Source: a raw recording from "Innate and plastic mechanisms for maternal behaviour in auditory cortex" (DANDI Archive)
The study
Mouse pups away from the nest emit ultrasonic distress calls, and virgin females can learn to retrieve them while co-housed with a mother and litter. The authors imaged calcium in excitatory or inhibitory auditory cortex neurons of female mice during pure tones, pup calls and calls morphed in tempo, to ask how much call sensitivity is innate and how experience and oxytocin shape it.

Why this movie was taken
It is one of many recordings, not chosen for its content, and may be uneventful. Mouse NV84 (C57BL/6) is a pup-naive virgin never co-housed with pups, a control for hearing calls under the microscope on three consecutive days; this is day 1. Calls with changed inter-syllable intervals were played, but sound times are not stored. In vivo two-photon imaging, one grey panel: an unnamed calcium indicator in excitatory neurons, brighter as calcium rises with firing. Clip 0 to 58.62 s, about 3.9 frames/s, raw frames 114-347 of 1220. Five-frame running mean (1.3 s) and slight spatial smoothing blur brief events; fixed contrast; fine flicker is photon noise. No motion or bleaching correction. Scale not recorded; the picture may be rotated or mirrored.

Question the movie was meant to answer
Do excitatory neurons in a naive female's auditory cortex change their calcium signal while tempo-morphed pup calls are played, and which cells, if any?

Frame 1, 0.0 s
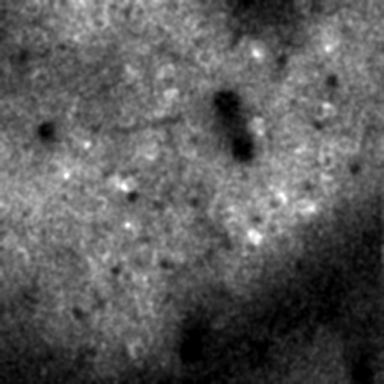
Excitatory neurons of a pup-naive female's auditory cortex lie here in a dense felt of their own dendrites and axons, the neuropil, whose pooled indicator signal gives the diffuse glow between cells. When a neuron fires, calcium enters through voltage-gated channels and the indicator brightens within a fraction of a second. How fast the signal falls depends on the indicator, which is unnamed here: after one spike the decay time is about 0.14 s for GCaMP6f and 0.55 s for GCaMP6s [PMC6664352], and it is longer after a burst. Pup calls reach these cells through the thalamus, while local inhibition, from neurons not labelled here, normally keeps responses brief and sparse. Varying the interval between syllables asks whether particular cells prefer a natural calling rhythm before any maternal experience.

Blood vessels carry no indicator, so the thick dark trunk among the cells is probably a vessel passing obliquely through the plane, and the thin dark line beside it a capillary. The broad dark band along one flank is probably the shadow of a larger surface vessel, hiding neurons beneath it.

Several somata appear as faint rings, consistent with indicator kept out of the nucleus, and most barely rise above the neuropil. A few compact cells are bright, including one beside the trunk, one beside the large vessel above it and one near the shadow's edge, but a single frame cannot separate recent firing from high expression or resting calcium.

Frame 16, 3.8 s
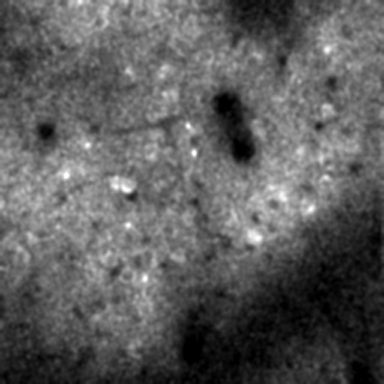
A cell beside the large vessel above the trunk is clearing calcium as the clip opens, which makes it the first good sign of earlier firing here. Its signal halves within about 0.8 s and is close to its usual level by about 2.6 s. The soma beside the trunk, only slightly raised at the start, also falls to its usual level over the first two seconds.

Two small spots between the capillary and the vessel trunk then light up together, absent at 3.1 s and bright by 3.8 s. They are smaller than the ringed somata, so they are probably dendrites cut across, perhaps of one neuron whose spikes or local inputs have just let calcium in. A further small process in the lower neuropil also brightens, by about a third, from about 3.1 s.

The neuropil brightens only gently over these seconds, by about 5%, which could be a weak rise in shared activity but is not an abrupt surge. The touching pair of somata further from the trunk changes by no more than about a tenth, too little to read as firing. The vessels stay in place and keep their contrast, so a change of focus is not needed to explain the local events. Without sound times, none can be assigned to a call.

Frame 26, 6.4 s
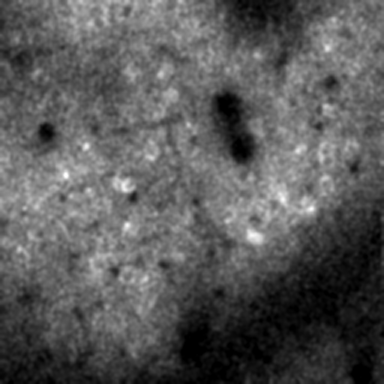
The paired processes between the capillary and the vessel trunk behave like one neuron that fired. They brighten together, stay bright through about 5.1 s, then fall: one keeps about a third of its rise at 5.6 s and a faint remainder beyond 6 s, the other is close to baseline by then. Allowing for the 1.3 s averaging, this fits one sharp calcium rise near 4.4 s in both, then a decline over about a second as calcium is cleared. Their shared timing suggests a dendrite of one neuron crossing the plane twice, or shared input to two.

Other structures join in modestly. A soma low in the neuropil, near the dim lower margin, rises by about a third from 4.1 to 5.1 s, and the small process in the lower neuropil stays bright to about 5.9 s. The compact cell or process below the touching somata brightens by 5.1 s, holds to 5.9 s and is back by 6.4 s, about as expected for a burst lasting only a few tenths of a second.

The neuropil is only about 3% above its usual level around 4.1 s and then eases back, so any shared activity is weak. The frame shifts sideways by much less than a soma's width and the capillary keeps its contrast, so movement explains these events poorly.

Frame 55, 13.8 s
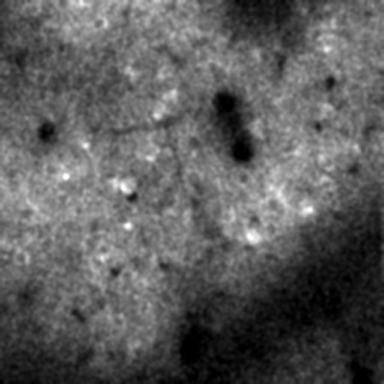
A few excitatory cells fire separately while most stay quiet. A tiny process or compact cell below the touching pair, toward the lower neuropil, rises from about 7.2 s, is more than twice its usual brightness at 8.4 s and is largely gone by 10.2 s. It stays up for about two seconds, longer than the averaging alone could make a momentary flash, so repeated spiking is plausible. A small structure beside the bright spot left of the touching pair rises over about 8.2 to 9.5 s, and the soma low in the neuropil also brightens by about 40%, so these three may share input.

A ringed soma across the trunk rises abruptly at about 12 s, is strongest near 12.3 s and fades by 13.8 s. Its fast onset and slower fall suit a burst of spikes followed by calcium clearance.

The neuropil rises by only about 2% near 8.7 s, so there is no strong population response. The tissue slips sideways by a small fraction of a soma's width near 7 s and again near 13.3 s, but no set of structures comes and goes together as a lasting change of depth would produce. The apparent sharpening and blurring of other rings and of the capillary is within the photon noise. The brightest cell by the shadow stays bright, which may mean high expression or resting calcium.

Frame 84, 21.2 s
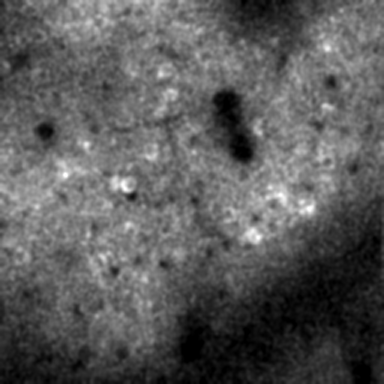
Several structures brighten within about a second of each other while most excitatory neurons hold steady. A soma or process cut by the upper border is very bright by 14.6 to 15.1 s, nearly gone by 16.4 s and absent at 17.4 s. The tiny process in the lower neuropil that was active near 8.4 s brightens again at 14.8 s, together with the small structure beside the bright spot left of the touching pair, as it did before. A second tiny process, just left of the compact spot below the touching pair, follows at about 15.6 s and is nearly lost by 17.4 s. The repeated pairing suggests shared input or parts of one neuron more than chance movement.

The neuropil lifts by about 3% around 14.6 s, so any wider recruitment is slight.

A ringed soma across the trunk brightens briefly at about 16.6 s, and the tiny process in the lower neuropil flashes a third time near 20.0 s. Each lasts only a few tenths of a second once the averaging is allowed for, which could be a single spike or a very short burst. The compact spot meanwhile fades slightly from 17.4 to 21.2 s, perhaps as calcium is cleared. The frame scarcely shifts sideways over this interval, and none of these events can be matched to a sound.

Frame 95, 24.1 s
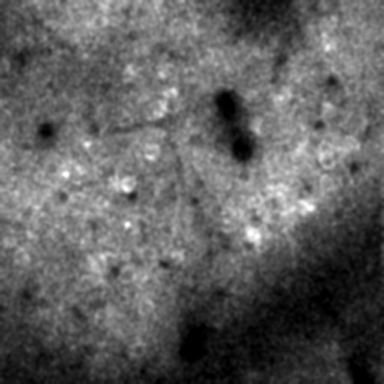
The best candidate for firing is again the compact cell or process below the touching somata. It is faint at 21.2 s, brighter by 21.8 s, strongest around 22.5 to 23.0 s at about a fifth above its usual level, then back to near that level by 24.1 s. The rise lasts more than a second even after the averaging is allowed for, which suits several spikes with calcium cleared between and after them. The touching pair just above changes much less, which argues for a local event. The same structure brightened near 5.5 s, so it has probably been active at least twice.

The neuropil, nearly level until about 23 s, begins to brighten at the very end, and by 24.1 s the tissue as a whole is about 5% above its usual level. Because each frame averages the moments just before and after it, the start of this rise may lie a little later than the frame shows. It spreads through neuropil on both sides of the trunk, so it is a candidate for shared activity and not another single cell. The capillary keeps its contrast and the frame moves sideways by less than a twentieth of a soma's width, so there is no clear sign of a change of plane.

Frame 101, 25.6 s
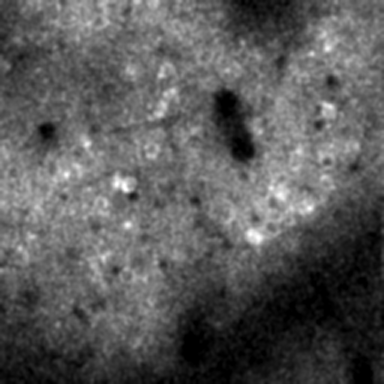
The patch now shows a shared surge: neuropil, somata and fine processes brighten together and fall back within the interval. The tissue holds about 7% above its usual level from 24.3 to 25.1 s and has returned by 25.6 s. Since the averaging dilutes and stretches anything brief, the event itself probably lasted about three raw frames, near 0.75 s, and reached roughly 15%. It is uneven, strongest along a band past both sides of the trunk and weak toward the upper left, and it seems to begin across the trunk about a quarter of a second before the opposite side. Such patchy, staggered brightening suits many neurons receiving common input. The trunk and shadow do not brighten with it and there is little sideways movement, so a laser fluctuation or simple displacement fits poorly, though a momentary depth change is not excluded. In mouse visual cortex, neuropil signals are likewise shared over at least 200 µm [PMC5519560].

A small process in the left neuropil, below the touching pair, flashes and is almost gone at 25.6 s. Somata left of the touching pair and beside the capillary brighten at the same time, so this flash was probably part of the surge. A soma across the trunk brightens from 25.3 s and is still bright at 25.6 s, after the surge has ended.

Whether a call, arousal or spontaneous activity drove the surge cannot be told.

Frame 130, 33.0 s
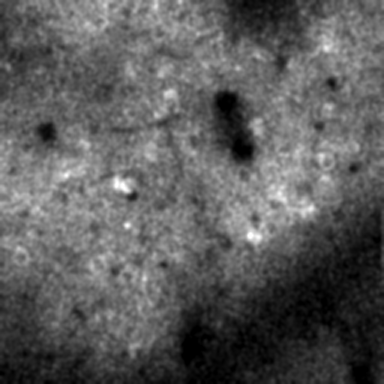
The excitatory neuron beside the vessel trunk gives the clearest sign of single-cell firing so far. Its soma is faint through 28.2 s, bright by 29.2 s, strongest around 30.2 s at about twice its usual level, much weaker by 31.7 s and nearly back by 33.0 s. Allowing for the averaging, the rise was sharp, near 29.7 s, with half of it cleared in well under a second and the rest over two to three. That suits a burst of spikes letting calcium in, followed by clearance. The trunk and surrounding neuropil change little, so neither focus nor a shared surge explains it.

It may not have fired alone. The left partner of the touching pair brightens by about a quarter at almost the same time, from 29.2 s, while its right partner stays steady. It brightens again, more weakly, over about 32.5 to 33.0 s. Coincident firing could reflect common input, or chance.

A tiny process in the neuropil to the left of the compact spot flashes at 26.9 s and again, more weakly, at 31.7 s. It also flashed near 15.6 s, so this is its third event, which makes noise or stray movement unlikely. The soma across the trunk that brightened at 25.3 s fades to its usual level by about 27 s, as expected if its calcium is being cleared.

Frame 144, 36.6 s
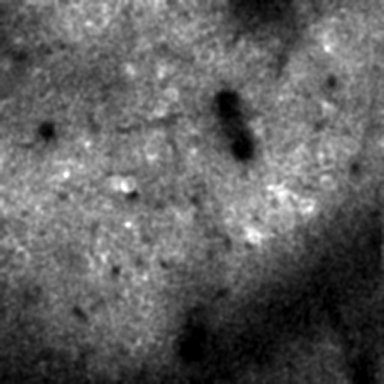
The interval begins with modest local firing and ends with a shared rise. A ringed excitatory soma in the lower neuropil, beneath the compact spot, brightens by about a fifth from 33.5 to 34.3 s, then fades by 35.8 s. A quick rise and slower decline suits a short burst of spikes followed by calcium clearance, though the change is small for so noisy a signal. The left partner of the touching pair stays up until about 34 s and then dims, as its earlier calcium rise would if cleared.

At 36.6 s several somata and processes near the shadow brighten together, and the neuropil rises with them: the tissue as a whole is about 5% above its usual level, and the group by the shadow rises more. This points to input shared by many neurons, strongest near the shadow. It resembles the surge of 24.3 to 25.1 s, though it begins more weakly and its end is not yet visible.

The frame shifts by only a small fraction of a soma's width, and the capillary keeps its contrast, so there is no clear evidence that the plane has changed. A depth change cannot be ruled out from one plane, and without sound times the rise cannot be tied to a call.

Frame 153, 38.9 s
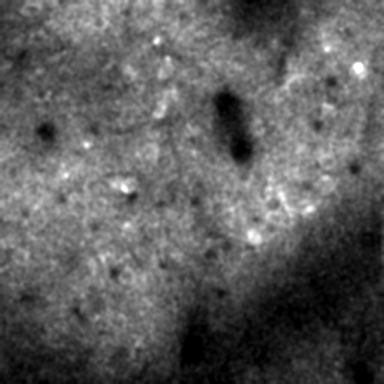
Excitatory neurons across the patch take part in a second shared surge. The tissue is already about 5% brighter at 36.6 s, stays raised, peaks near 7% at 38.1 s and falls to about 3% by 38.9 s. There seem to be two waves. The first, to about 37.4 s, is strongest in the somata and neuropil beside the shadow. The second, near 38.1 to 38.7 s, is more widespread and, allowing for the averaging, probably reached about a tenth above the usual level.

A compact cell far across the trunk, just beyond a small dark vessel profile, lights up within the second wave. It is absent at 37.4 s, visible at 37.9 s and more than twice its usual brightness by 38.4 to 38.9 s, which fits one abrupt calcium rise near 38.4 s. A fine process near the upper vessel, a thin process by the shadow and the structures just above the capillary brighten with it, and a tiny spot farther above them follows at 38.7 to 38.9 s. Vessel profiles and the trunk stay put and do not brighten, and the frame moves sideways by less than a tenth of a soma's width.

Shared input to many cells therefore seems likelier than movement, though a brief depth change is not excluded. Whether a call drove it is unknown.

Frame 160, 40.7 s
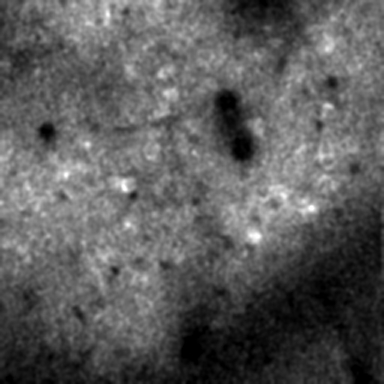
The surge ends and calcium is cleared from the cells that took part. The compact cell far across the trunk weakens from 38.9 to 39.4 s and is only about a fifth above its usual level by 40.2 s. Allowing for the averaging, it had begun to fall soon after its peak near 38.4 s and declined over about a second and a half, a course that suits a short burst of spikes. The process near the upper vessel, the thin process by the shadow and the structures above the capillary fade at about the same time, as expected if they were active in the same event.

The tiny spot above the capillary structures is slightly later. It is bright through about 39.9 s and gone by 40.4 s, and its signal probably came from only two raw frames near 39.2 to 39.4 s, so it could be a very short burst or a stray movement.

The neuropil falls to about 2% below its usual level near 39.4 s and then recovers, so no new surge begins. The soma beside the trunk shows no burst to match its earlier one. The capillary and ringed somata seem clearer as the surge passes, but the change is within the noise and does not show that the plane moved.

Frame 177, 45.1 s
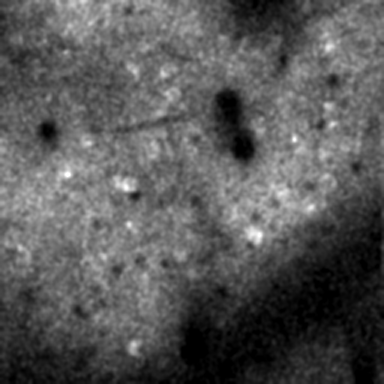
Two excitatory structures give the best signs of firing. A soma low in the neuropil, near the dim lower margin, is not distinct through 43.0 s, faintly visible at 43.5 s, clear by 44.3 s and brightest at 45.1 s, about half above its usual level. Calcium building up over repeated spikes could produce this rise, and the same soma brightened more weakly near 4, 8 and 15 s, but no decline has been seen yet.

Across the trunk, a small structure at the lower edge of the upper ringed soma, beside a dark vessel profile, brightens from 43.5 s, roughly doubles by 44.5 s and is already weakening at 45.1 s. It stays up for over a second beyond what the averaging could add, so a sustained burst is likely.

The small spot left of the touching pair rises by about 15% at 43.0 to 44.0 s and then weakens, which could be a brief burst, and the tissue lifts by about 2% at the same time. Nearer the trunk, a tiny spot appears from 44.8 s and is brightest at the end, too late to judge.

The soma beside the trunk shows no second burst. The neuropil shows no strong surge, and the tissue starts to slip sideways only at about 45 s, after these rises began.

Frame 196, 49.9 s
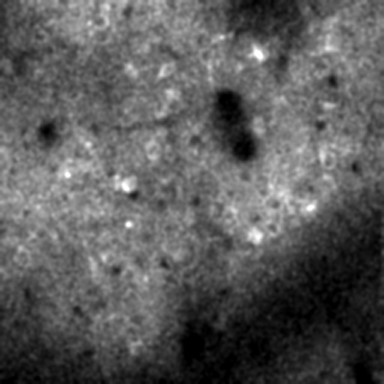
The excitatory soma low in the neuropil now shows the decline it lacked. It reaches about twice its usual brightness near 46.5 s, weakens by 47.6 s and is barely traceable by 49.1 s. A slow rise and a fade over about two seconds suit calcium building up over several spikes and then being cleared. The tissue slides sideways between about 45 and 48 s, by up to about a fifth of a soma's width, which could sharpen the peak but not create the whole rise and fall.

Two aligned spots just above the trunk are absent at 46.6 s, bright at 47.6 and 48.4 s, and leave a faint line at 49.1 s. They are probably parts of one dendrite or axon, and the lingering signal suggests calcium clearance, though they appear while the tissue is still settling. The tiny spot across the trunk was strongest near 45.5 s and is gone by 46.6 s. Its fall over about a second could be a short burst, but it coincides with the slide.

At 49.9 s a compact structure lights up beside the upper vessel. It lies where a cell was bright and fading as the clip began, and fine processes brighten nearby, so renewed firing of that cell is a strong possibility. The neuropil shows no common surge, even while the tissue moves, so movement alone does not produce one.

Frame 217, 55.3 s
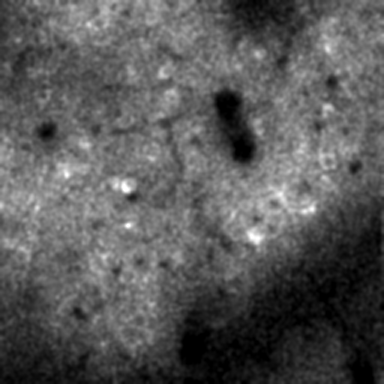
The compact excitatory cell beside the upper vessel now gives one of the clip's best firing candidates. Already bright at 49.9 s, it is about twice its usual brightness from 50.4 s, stays near that level until about 52 s, then weakens through 52.7 and 53.5 s to a faint spot at 55.3 s. Allowing for the averaging, it jumps near 50.2 s and rises again near 51.5 s, as expected if two or more bursts of spikes kept calcium high before it was cleared. The same cell was bright and fading when the clip began, so this is its second sign of firing, and no other part of the field changed in the same way. Sustained activity in one cell explains this better than a shift of depth.

Fine processes nearby and above the trunk light up with its onset and vanish by 51.7 s, and could belong to the same neuron. The capillary's descending branch becomes more distinct by 54.3 to 55.3 s, which may be a small change of focus, but only after the cell had faded.

The touching pair stays bright, and the neuropil keeps within 3% of its usual level, with no common surge. One local event cannot be tied to a call.

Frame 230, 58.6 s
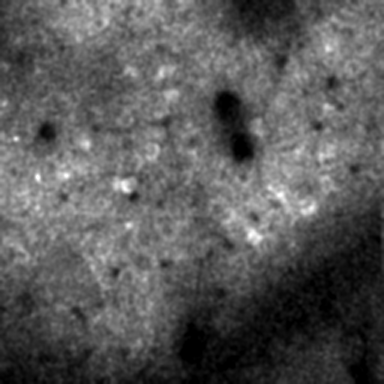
Two tiny structures among the excitatory neurons left of the touching pair, one near a dark round vessel profile, light up together: both absent at 57.6 s, bright at 58.1 s and still there at 58.6 s. They are too small for whole somata in this plane, so they are probably processes, perhaps of one neuron. The clip ends before a decline could show calcium clearance. Their joint, abrupt onset resembles that of the paired processes near 4.4 s, which did fade over about a second, so firing is plausible, though a brief movement is not excluded.

The structure beside the upper vessel has now faded into the neuropil, consistent with completed clearance. The tissue hardly moves sideways and the neuropil stays about 2% below its usual level, so no surge closes the clip.

Over the clip, several cells probably fired separately, best seen beside the trunk and the upper vessel. The patch also brightened together twice, briefly at 24.3 to 25.1 s and more unevenly from about 36.4 to 38.9 s. These shared surges are what a population response to sound could look like, but spontaneous activity or arousal could produce them too. Without sound times neither a call response nor its absence can be established.

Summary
Excitatory auditory cortex neurons admit calcium when they fire, so the indicator brightens quickly and fades as calcium is cleared. In this pup-naive female, activity takes two forms. Single cells fire separately: the soma beside the vessel trunk (bright from 29.2 s, strongest near 30.2 s, nearly at its starting level by 33.0 s), the soma low in the neuropil (rising from 43.5 s, brightest near 46.5 s, nearly gone by 49.1 s) and the cell beside the upper vessel (fading at 0 s, then about doubled from 50.4 to 52 s and faint by 55.3 s). The paired processes near 4.4 s rise together and decay over about a second, as one neuron's dendrite might.

The patch also brightens together twice. At 24.3 to 25.1 s neuropil, somata and processes rise by about 7% in the averaged frames, probably about 15% for under a second. From about 36.4 to 38.9 s a longer, uneven surge is strongest first by the shadow, then more widespread, with a cell far across the trunk firing in it.

The tissue moved little, apart from sideways slips near 7, 13 and 28 s and a slide at 45 to 48 s, and no shared surge accompanied these. Lasting changes of depth are not evident: the capillary keeps nearly the same contrast, apart from brief changes near 16 and 55 s.

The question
Yes, for calcium change; unknown for responses to calls. The soma beside the trunk, the low soma, the cell by the upper vessel, the far cell across the trunk (37.9 to 39.9 s), ringed somata across the trunk (near 12.3 and 25.9 s) and several small processes changed, and the population rose together at 24.3 to 25.1 s and 36.4 to 38.9 s. Vessels did not brighten with the surges, so changing illumination explains them poorly, although a very brief depth change is not excluded.

Sound times are missing, so none of these events can be called a response, and tempo preference cannot be judged. The shared surges are the events most worth testing against the sound record, because neuropil can respond to stimuli more reliably than nearby somata, as in mouse visual cortex [PMC5519560].

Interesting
1. The 24.3 s surge seems to start across the trunk about a quarter of a second before the opposite side. A similar surge in another recording of this mouse's same field, on the same day, starts on the same side. This could reflect input arriving or spreading through cortex in a set order. I am fairly confident of the surges, less so of the delay. Faster imaging with sound times, pupil and movement records would show whether calls, arousal or spontaneous activity starts them.

2. Some small structures are active repeatedly: the process left of the compact spot near 15.6, 26.6 and 31.4 s, and one in the lower neuropil near 8.4, 14.8 and 20.0 s. They may be parts of active neurons whose somata lie outside the plane. Recurrence is clear, but their identity is not. Volumetric imaging, or sparse labelling, would trace them to their somata.

3. The cell by the shadow stays bright throughout. It may have high indicator expression, raised resting calcium or sustained firing. The persistence is certain but the cause is not. Lifetime imaging with a suitable calibrated indicator, or targeted recording, would test resting calcium and firing.

